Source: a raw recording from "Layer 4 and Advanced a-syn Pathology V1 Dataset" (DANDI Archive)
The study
Alpha-synuclein preformed fibrils, which seed Lewy-like aggregates, were injected into mouse primary visual cortex (V1). Neuronal calcium was then imaged in vivo, in layer 4 at 3-6 months and in another mouse line at a later stage of pathology.

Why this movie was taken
It is one of many runs collected to follow activity over the months after injection; it was not picked for what it shows. Live Scnn1a-Cre:GCaMP8s mouse 1155, V1, 4 months after injection; the file does not say whether it got fibrils or was a control. Two-photon imaging of GCaMP8s, mainly in layer 4 excitatory neurons; it brightens when they fire and does not label aggregates. Left: fluorescence. Right: dF/F in the same field, against each pixel's 30th percentile in this clip, black 0% to white +129%; fine speckle is noise and embossed edges are tissue motion. Raw rate 10 Hz, 4 frames averaged, so 0.4 s per movie frame and brief events are blurred. The clip is 0-59.6 s, from raw frames 1151-1750 of 3000. Frames were rigidly aligned and smoothed; contrast is fixed within this movie only. Scale not recorded; the picture may be rotated or mirrored.

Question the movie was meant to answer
What spontaneous activity do the labelled neurons in this field show, and when and where?

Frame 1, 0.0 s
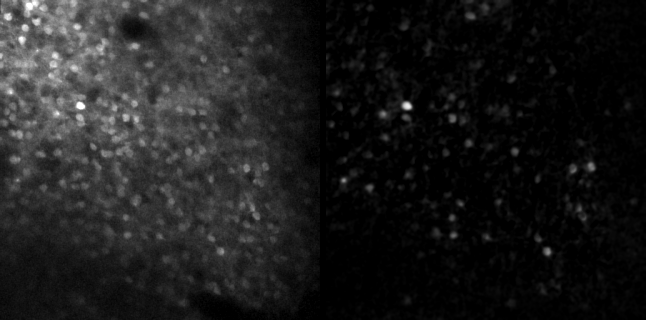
Layer 4 excitatory neurons of mouse V1 fill this field. In the normal circuit they receive visual drive from the thalamus, excite one another locally and pass activity mainly to layer 2/3, while inhibitory interneurons, which this Cre line should leave largely unlabelled, keep firing sparse. When a neuron spikes, voltage-gated channels admit calcium; GCaMP8s binds it and brightens, then dims over a fraction of a second or longer as pumps and buffers clear it. The run asks what these cells do spontaneously four months into a study of seeded alpha-synuclein, which could alter synapses or excitability; whether this mouse received fibrils is unknown.

Hundreds of somata express the sensor, packed among hazy neuropil, with dark gaps that are probably blood vessels. Resting brightness is uneven, which may reflect expression or optics and does not rank cells by firing.

The network is now in a sparse state. One soma is strongly elevated above its own baseline, probably after a burst of spikes, while the cell beside it is only weakly raised. A few dozen others, scattered across the field, show modest calcium, and most labelled cells sit near baseline. The neuropil shows no broad rise, so there is no sign of a population-wide event at this moment.

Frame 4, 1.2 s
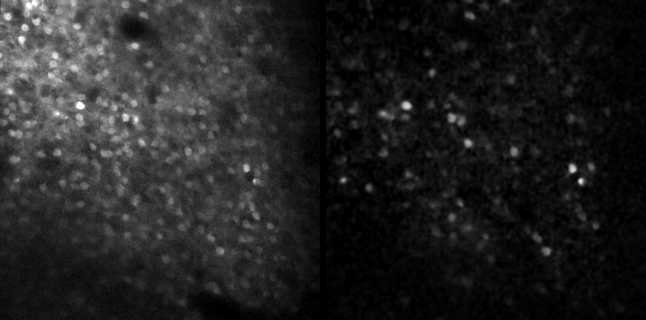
Individual neurons are recruited at slightly different times within a still-sparse network, while the diffuse signal rises across the field. Beside a small dark gap, one neuron that was already modestly active climbs to about double its baseline by 0.8 s; its neighbour climbs through 0.8 and 1.2 s, while a third cell close by dims. Shared input or local excitation could link them, but at 0.4 s per frame the order does not show that one drove the other.

The neuron that was strongest at the start remains high throughout. GCaMP8s usually decays substantially within about a second after a short burst, so this cell probably kept firing, though a large calcium load clearing slowly is possible. Near the centre, an adjacent pair and another soma gain calcium more gradually, consistent with accumulating spikes.

The diffuse signal gains about 7% from 0.0 to 1.2 s over bright and dim areas alike. Widespread axonal and dendritic activity could do this, but so uniform a rise could also include a shared optical or blood-volume change. The number of clearly raised somata hardly grows with it, so this is not a population-wide burst.

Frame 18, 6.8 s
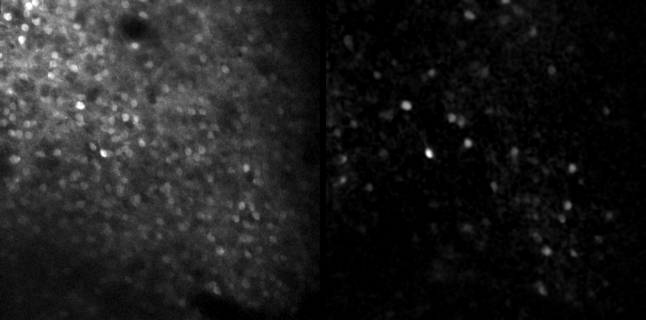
Firing shifts between individual neurons while the layer 4 network stays sparse. The initially strongest cell climbs again by 2.0 s and stays high to 3.6 s, then eases to about two thirds of its baseline above rest by 6.0 s, holding there or slightly higher to 6.8 s. A peak and plateau held this long suggest continued spiking that then waned. A nearby soma, only modestly raised from 3.2 to 4.8 s, jumps by 6.0 s and is the strongest by 6.8 s, probably through a burst. A thin process, likely a dendrite, brightens faintly with it, as expected if spikes spread back from the soma and admit calcium there.

Near the small dark gap, the second neuron of the pair fades almost to baseline while its partner stays raised, and a third cell below them peaks around 3.6 to 4.0 s. One member of the central pair remains moderately active throughout; the other is only weakly raised. The diffuse signal wavers by several percent without any sustained climb. These staggered time courses suggest largely independent firing, with no sign that activity is transmitted along a chain of cells.

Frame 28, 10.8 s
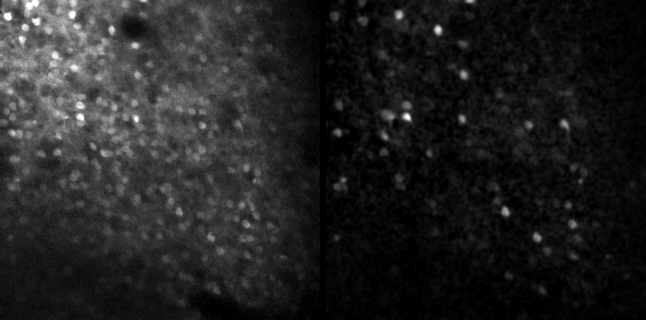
Layer 4 turns over most of its strongest firing cells while remaining sparse. The soma that led at 6.8 s loses most of its calcium by 8.8 s, and its process fades with it, as expected once a burst ends and calcium is cleared. Beside the large dark gap, probably a vessel, a neuron begins to rise at 8.0 s, is strong by 8.4 s and stays high through 10.0 s before easing. Two others in that region jump in the same 0.4 s step, at 8.4 s. Shared input could recruit them together. The tissue shifts slightly in that frame and could exaggerate the steps, but all three stay raised for seconds, which favours real firing.

Durations differ between cells: one farther away is raised from 7.6 s to the end, suggesting repeated spiking. The central pair fades by 8.8 s, then one member, or a cell overlapping it, recovers by 10.0 s.

Between 10.0 and 10.8 s, a different soma climbs steeply to become the strongest, with modest rises in adjacent cells. Elsewhere another brightens together with a short process, probably a proximal dendrite. The diffuse signal, at baseline at 8.8 s, is about 7% above it at 9.6 and 10.8 s, without a matching rise in the number of active somata, so these small groups do not amount to a population event.

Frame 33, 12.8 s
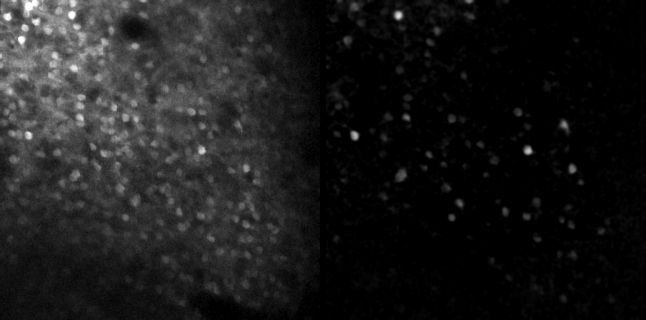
A new neuron becomes one of the strongest of the still-sparse layer 4 network, and its time course fits a burst followed by continued spiking. Its soma begins to rise at 11.2 s, is strong by 11.6 s and remains so at 12.8 s. A long thin process, either dendrite or axon, appears with it at 11.2 s, is brightest at 11.6 to 12.0 s and has lost more than half of its signal by 12.8 s, while the soma keeps about four fifths. Thin processes have a high surface-to-volume ratio, so calcium may clear faster there than in the soma; the process is faint, and a field-wide dimming at 12.8 s makes its loss look more complete than it is.

The leader at 10.8 s holds until 11.6 s, then declines steadily as its firing presumably wanes. Two neurons close to each other elsewhere peak together at 11.6 s and decay, while a larger soma gains calcium slowly. Others become prominent at 12.4 to 12.8 s.

The diffuse signal stands about 10% above baseline at 11.6 to 12.0 s, its highest so far, then falls to 2% below it by 12.8 s. Synaptic and axonal activity may have surged and ebbed, though a shared optical change could contribute; individual somata stay active regardless.

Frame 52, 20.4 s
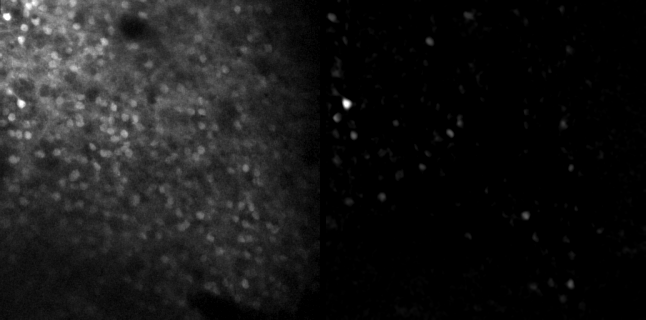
Layer 4 passes through a few seconds of stronger, overlapping firing and then quiets. By 13.6 s two widely separated somata have climbed steeply, with a weak diffuse lift at 13.6 to 14.0 s. By 15.2 s two other neurons have become strong, and the lift persists mainly around one group of modestly active cells. Another neuron gains calcium more gradually, peaking near 16.8 s. About twice as many cells are strong at 14.8 to 17 s as at 12.8 s, and several stay high through 18.0 s, suggesting repeated spiking, while most labelled somata remain near baseline. Shared input or a change in brain state could raise these cells together, but their staggered peaks argue against one synchronous event.

Between 18.8 and 19.2 s the whole field dims abruptly by about 8%, in bright and dim areas and inside the dark gap alike. Ebbing diffuse activity could do this, but an optical or blood-volume change could too, and it makes somata look weaker than they are. Several leaders are still well raised at 19.2 s; their calcium falls mainly over the next 1.2 s, so somatic quiet follows the field-wide drop. One soma stays high through the lull and climbs to become the strongest at 20.4 s, with a short attached process, probably a dendrite, consistent with a renewed burst.

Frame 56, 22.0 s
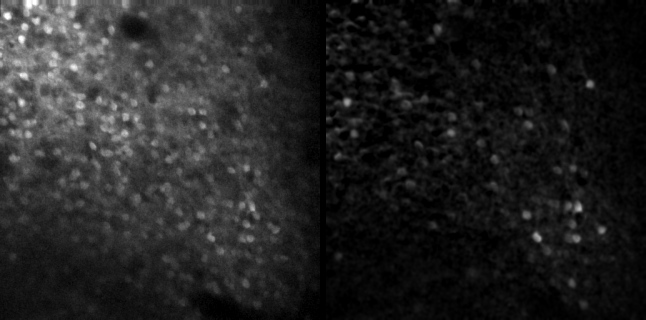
Layer 4 emerges from the lull with a spatially grouped recruitment on the side of the field away from the earlier leader, while somatic firing elsewhere stays low. That leader holds through 20.8 s, then declines steadily as its burst presumably ends. Within the group, one neuron rises by 20.8 s and stays raised, another is clearly up by 21.6 s, and several close neighbours join by 22.0 s, when one soma climbs steeply. Farther off, another soma also turns on abruptly at 22.0 s. Fewer cells are active than during the overlapping firing at 14 to 17 s, so this is a local event rather than a broad one. The diffuse signal does recover broadly, from about 5% below baseline at 21.2 s to 9% above it at 22.0 s, consistent with increased axonal and dendritic activity.

The tissue shifts at the same time, producing embossed edges around many cells near the old leader, so their small changes cannot be read as firing. The mouse may have moved: in V1, locomotion and arousal often raise activity, which could explain this recruitment. A focus or other optical change may contribute to the diffuse rise, but less readily to the strong, compact somatic rises at different times.

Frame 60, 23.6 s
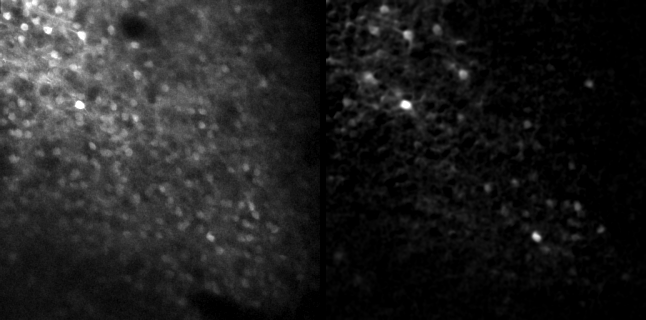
Layer 4's diffuse signal reaches a peak at 22.4 to 22.8 s, about 12% above baseline and the highest so far, then drops by more than half by 23.6 s as strong firing shifts into the brightly labelled region. In the earlier group, most neighbours fade after 22.4 s and one bright soma holds until 23.2 s before dropping, as expected when spiking wanes. Another group member pauses at 22.4 s, when the tissue shifts, then gains calcium to become strong at 23.2 to 23.6 s. The isolated cell that turned on at 22.0 s peaks at 22.4 s and declines slowly.

In the brightly labelled region, the neuron that led at the start of the movie rises modestly through 23.2 s, then climbs steeply to become the strongest again by 23.6 s. Fine processes appear around it, probably its dendrites carrying calcium from back-propagating spikes. Several other somata in the same region gain calcium from 22.8 s, most of them in the same step at 23.6 s, one with a short process; shared local input is possible.

Residual tissue motion is still evident, and sharper cells and fibres there suggest a slight focus change, which may exaggerate the weaker and simultaneous rises. It is less likely to explain the leader's steep, compact rise.

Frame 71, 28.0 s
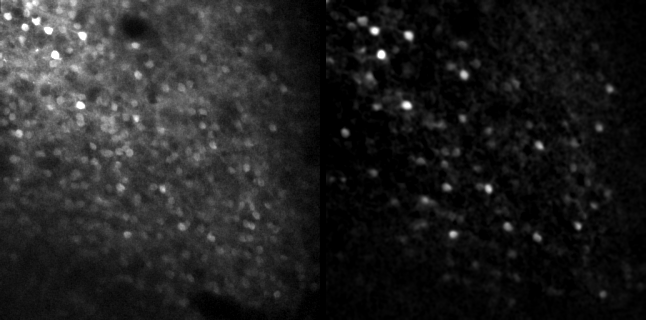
Layer 4 enters its most active stretch so far: persistent firing in the brightly labelled region, joined by a wider recruitment of scattered neurons. The leader from 23.6 s stays high for over four seconds. Three other cells of that region strengthen by 25.2 s and also remain raised. This outlasts the usual GCaMP8s decay, so repeated spiking is likely. A lasting focus offset could inflate these plateaus, but a fourth neuron climbs over 26.0 to 27.2 s while its neighbours barely change, and another neighbour fades, so the cells are not simply moving together.

In the earlier far-side group, the neuron that strengthened at 23.2 to 23.6 s loses calcium steadily through 26.4 s. From 26.8 to 27.2 s several separated somata around it and toward the field centre turn on together, as the diffuse signal rises to about 8% above baseline. By 28.0 s one of these fades while others strengthen or join. From 25 s onward roughly twice as many neurons are raised as at 22 to 23 s, more than in the overlapping firing at 14 to 17 s. Shared input or an arousal change could explain this loose synchrony, but most cells still stay near baseline.

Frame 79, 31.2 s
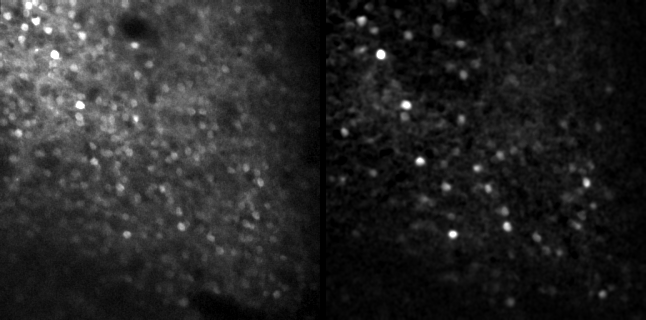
Layer 4 stays widely active while the loosely synchronous group breaks apart, each neuron following its own firing history. In the brightly labelled region, two of the long-raised somata decline from 28.8 s to about three quarters of their baseline above rest by 30.0 s and roughly half by 31.2 s, while two others remain strong. Because close neighbours diverge, a shared focus offset cannot by itself explain the plateaus; repeated spiking in the cells that persist is more likely.

Among the recently recruited cells, one soma peaks at 28.4 s and falls to about a third of that by 30.8 s, as expected after a short burst. Another strengthens by 29.2 s and holds to the end, and a third peaks at 29.6 to 30.0 s before easing.

New cells join at different speeds. One gains calcium stepwise from 29.2 s to become among the strongest, suggesting accumulating spikes; another, far across the field, is strong within two steps at 30.4 to 30.8 s, more like a burst. The diffuse signal rises to about 10% above baseline at 30.0 s and 13% at 31.2 s, its highest so far, with many somata raised at the same time. Wider axonal and dendritic activity is likely, although the tissue also shifts at 30.8 to 31.2 s.

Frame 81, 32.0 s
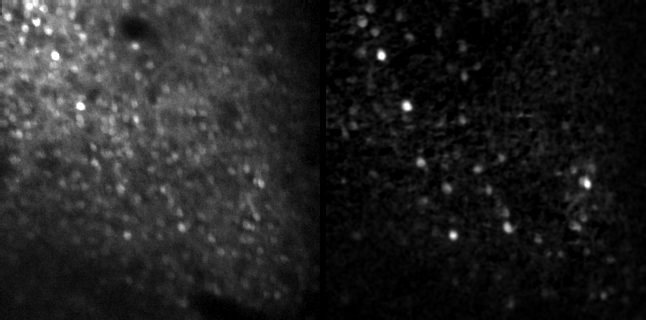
Layer 4's widest diffuse rise peaks just as the tissue moves, so the apparent turnover in this interval mostly reflects brain motion, while the broad rise itself began earlier. At 31.6 s the diffuse signal is about 13% above baseline, the highest so far, and many cell outlines and dark gaps sharpen together. By 32.0 s around twenty somata across the field have lost signal in one step, and streaked edges remain. A brief depth shift that moves cells through the focal plane explains this better than so many neurons switching within 0.4 s. The mouse may have moved, but the imaging alone cannot confirm that.

Two strong somata in the most brightly labelled region stay high throughout, so their calcium load is probably real and sustained by spiking. A third, nearer the field centre, dims by 32.0 s, through waning firing or residual defocus. On the opposite side, one neuron strengthens at 32.0 s with a faint lift around it, despite the general dimming. A new burst is plausible there, but motion could contribute. The diffuse signal eases but is still about 8% above baseline at 32.0 s, so broad activity may be outlasting the shift.

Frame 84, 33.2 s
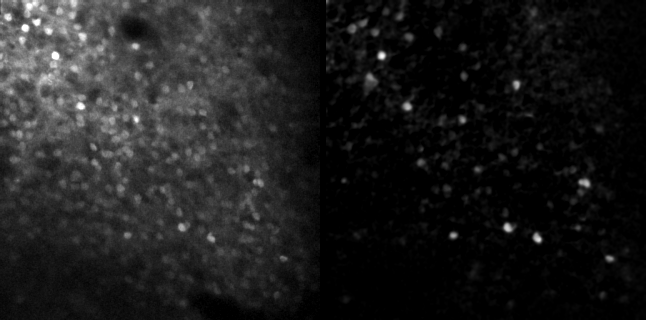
Layer 4 returns to sparser, staggered firing after the movement as the diffuse rise ends. The neuron that strengthened at 32.0 s stays high through 32.8 s, and an adjoining soma brightens strongly at 32.4 s. Both decline by 33.2 s, which supports my earlier suggestion of a real burst, probably now clearing. Their near-coincidence could reflect shared input, but optical overlap between touching cells could exaggerate it.

Another soma, only weakly raised until 32.4 s, jumps at 32.8 s and holds, while its strong neighbour barely changes. A more distant cell builds over 32.8 to 33.2 s, and one of two faint neighbours then climbs alone at 33.2 s. Such separate onsets fit individual spiking better than a shared focus change.

Several previously raised cells lose calcium gradually, including one of the two sustained somata in the brightest region; the other stays high. A hazy, triangular patch beside them appears at 32.8 s, perhaps a cell with a proximal dendrite or one slightly out of focus. The diffuse signal is still 11% above baseline at 32.4 s, then collapses to 3% at 32.8 s and to baseline at 33.2 s, as expected if axonal and dendritic activity ebbs quickly.

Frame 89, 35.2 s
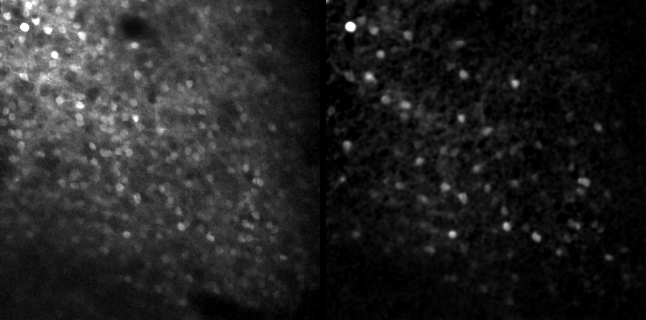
Layer 4 moves from sparse firing into a gradual, wider rise, led by one strong burst. In the most brightly labelled region, a soma that is only weakly raised at 33.2 s doubles its elevation by 33.6 s, reaches the top of the display range by 34.0 s and stays there to 35.2 s. Continued spiking probably sustains it, though slow clearance of a large calcium load could contribute. Its close neighbours barely change, so focus alone is an unlikely cause, despite a small tissue shift at 33.6 s.

Several earlier leaders lose calcium slowly, including the sustained soma nearby, as expected when firing wanes. The triangular patch beside it persists and resolves into a brighter, compact core, supporting a soma with a proximal dendrite.

The diffuse signal climbs from 2% below baseline at 34.0 s to about 8% above it at 35.2 s, while scattered somata across the field gain modest calcium, some only by 34.8 to 35.2 s. Shared input or rising arousal could drive axons, dendrites and cells together; slow refocusing after the movement could add to the diffuse part.

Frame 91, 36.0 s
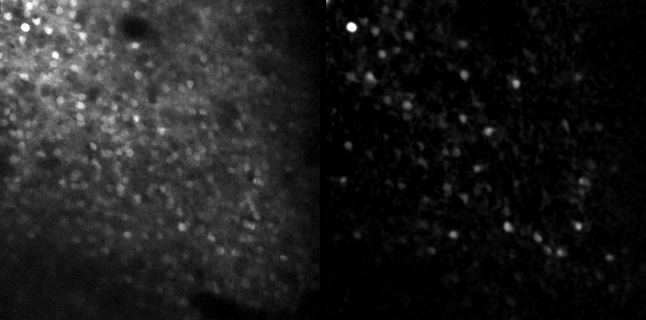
Layer 4 loses its diffuse rise within 0.8 s, leaving a sparse set of strongly active neurons. The neuropil eases slightly by 35.6 s and falls across most of the field by 36.0 s, as expected if axonal and dendritic activity ebbs and calcium clears. The tissue also shifts slightly by 36.0 s, leaving crescent-shaped edges on some somata, so a focus change may exaggerate this drop and the weaker somatic dimming.

The leading neuron in the brightest region stays near the top of the display range, so it has probably kept spiking. Other cells run against the general dimming: a soma near the field centre gains calcium stepwise, and on the far side two separate somata, both weak at 35.6 s, brighten at 36.0 s. New spiking is likely, although motion could contribute to these late rises.

The brief wider rise therefore did not develop into sustained population activity.

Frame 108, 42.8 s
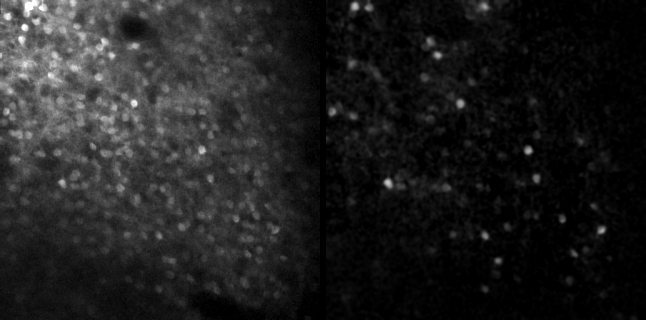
Layer 4 falls into a second deep lull, in which the diffuse signal drops first and the somata follow, then resumes sparse firing with a largely new set of neurons. From 36.4 to 37.2 s the whole field dims to about 10% below baseline, nearly as far as in the lull at 19.2 to 20 s. Ebbing diffuse activity or a shared optical change could produce so uniform a drop. Many somata remain raised beneath it at 37.2 s, but their number falls by about a third by 38.4 s, as waning firing and calcium clearance would produce. The long-lasting leader declines after 37.2 s and is below 40% by 40.4 s, so its sustained firing has probably ended. Two adjoining cells near the field centre still brighten at 38.4 s, then fade.

The diffuse signal recovers abruptly at 38.8 s, yet few somata are active until about 41.2 s, so recovery of cell firing lags and is staggered. One neuron across the field rises at 38.8 s and another near the large dark gap at 39.2 to 39.6 s; both stay raised beyond 41.6 s. At 41.6 s the neuron that burst at 11.6 s fires again and becomes strongest, but it has eased by 42.8 s, while a distant neuron strengthens beside faintly raised cells and neuropil. By 42.8 s the lift is clearest in the brightly labelled region, suggesting renewed local activity rather than a field-wide event.

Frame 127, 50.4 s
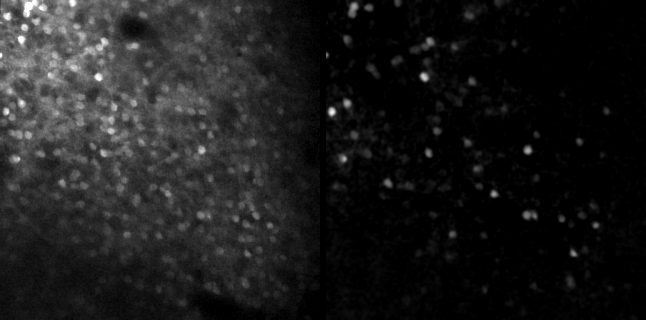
Layer 4 replaces most of its leading neurons while diffuse activity ebbs and returns around them. The diffuse lift of 42.8 to 43.2 s is gone by 44.0 s. A wider one, about 6 to 7% at 44.8 to 46.8 s, has subsided by 48.0 s, and another at 49.2 s has collapsed by 50.4 s. Shared input or arousal could drive such waxing and waning, though optical changes could contribute. Strong somatic firing does not simply follow it: few cells are strong at 46.4 s, whereas two distant neurons are strong in the 48.0 s lull.

The leader at 42.8 s peaks at 43.2 s, eases, recovers briefly near 47 s and then wanes, while the cell near the large dark gap has faded by 45.6 s. Far across the field, a neuron next to a previously active cell takes over by 45.6 s as that cell dims, probably separate bursts. One of the two new leaders peaks near 49.2 s and declines, while the other stays high, suggesting repeated spiking. The neuron that burst at 11.6 and 41.6 s fires again at 48.4 s, more than doubling its signal in one step, so recurrent bursting may be a property of this cell or its inputs. Another soma in the brightly labelled region builds stepwise to 50.4 s, consistent with accumulating spikes.

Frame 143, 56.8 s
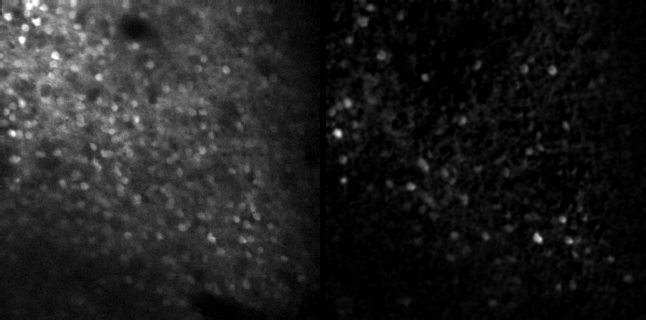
Layer 4 keeps several strong neurons firing until about 54.8 s, then loses most of them within about a second as the tissue begins to move. The stepwise-building soma in the brightly labelled region peaks at 52.4 to 53.6 s, holds to 54.8 s, then loses much of its calcium by 55.6 s, fitting sustained spiking that then waned. Far across the field, another neuron rises abruptly by 52.4 s and is among the strongest at 53.6 s before decaying, more like a burst. By 56.0 s only a few strong cells remain of about ten; firing probably waned in several, but tissue shifts at 55.2 and 56.0 s may have exaggerated the loss.

Two close neighbours diverge: one peaks at 54.8 s and fades, while the other climbs stepwise to become the strongest in that region by 56.8 s. Separate spike trains explain this better than a shared focus change.

The diffuse signal lifts faintly at 51.6 s and ebbs by 53.6 s. At 56.8 s rings and embossed edges spread through the tissue, so the diffuse rise and several weak new somata may reflect motion. One far-side soma, absent at 55.6 s, builds over 56.0 to 56.8 s and is compact and strong enough to suggest real firing.

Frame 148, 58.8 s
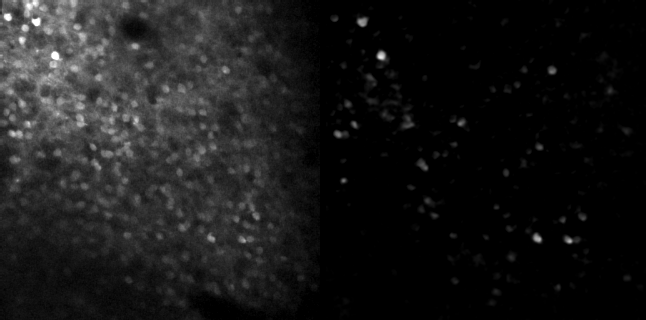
Layer 4 shifts its strongest firing again as the diffuse signal collapses, leaving a sparse set of active neurons. In the brightly labelled region, the soma that led at 56.8 s holds to 57.2 s, then loses calcium steadily as its firing presumably wanes, while a close neighbour rises modestly by 58.0 to 58.4 s. Another soma there gains calcium gradually throughout and becomes the strongest by 58.4 s, suggesting accumulating spikes.

The far-side soma stays high through 58.4 s before easing, which supports my earlier reading of real firing rather than motion. A cell near it is already raised at 57.2 s, dips in the 58.4 s frame and is back by 58.8 s; the tissue shifts most just then, so this flicker is probably motion and not a new burst.

From 57.6 s, neuropil and weak somata brighten in a patch of the labelled region, perhaps from local axonal and dendritic activity, then fade by 58.8 s. The wider haze falls mainly between 58.0 and 58.8 s, to about 7% below baseline; ebbing activity could explain this, but crescent edges at 58.0 to 58.4 s suggest that motion or refocusing contributes.

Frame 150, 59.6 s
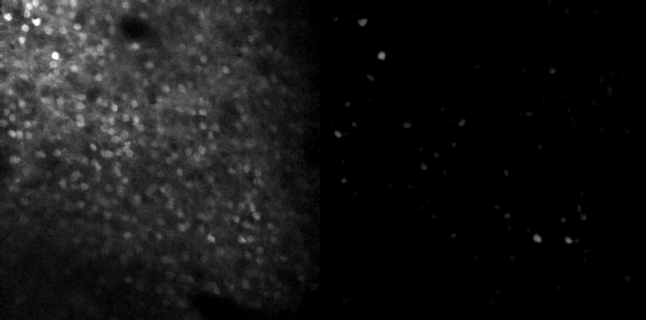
Layer 4 ends the clip in the deepest field-wide dimming of the minute, with a modest loss of somatic activity and no new strong burst. The local patch in the brightly labelled region loses most of its signal by 59.2 s, leaving one compact soma that drops by 59.6 s, and a separate cell across the field also fades over this interval. The region's leader and the two far-side neurons stay well above the rest. They look weaker at 59.6 s mainly because the whole field falls by about 8% in that last step, to 14% below baseline; allowing for this, they are still clearly raised, so their firing need not have stopped. The fall is of similar size in bright and dim areas and in the dark gap, so ebbing diffuse activity, a blood-volume change or an optical shift could each contribute.

Over the minute, these neurons showed sparse, staggered firing with changing and sometimes recurring leaders, a more active stretch around 25 to 31 s, and brief field-wide rises and lulls, some confounded by motion. No clear population-wide synchronous burst appeared, and this clip cannot link the pattern to alpha-synuclein.

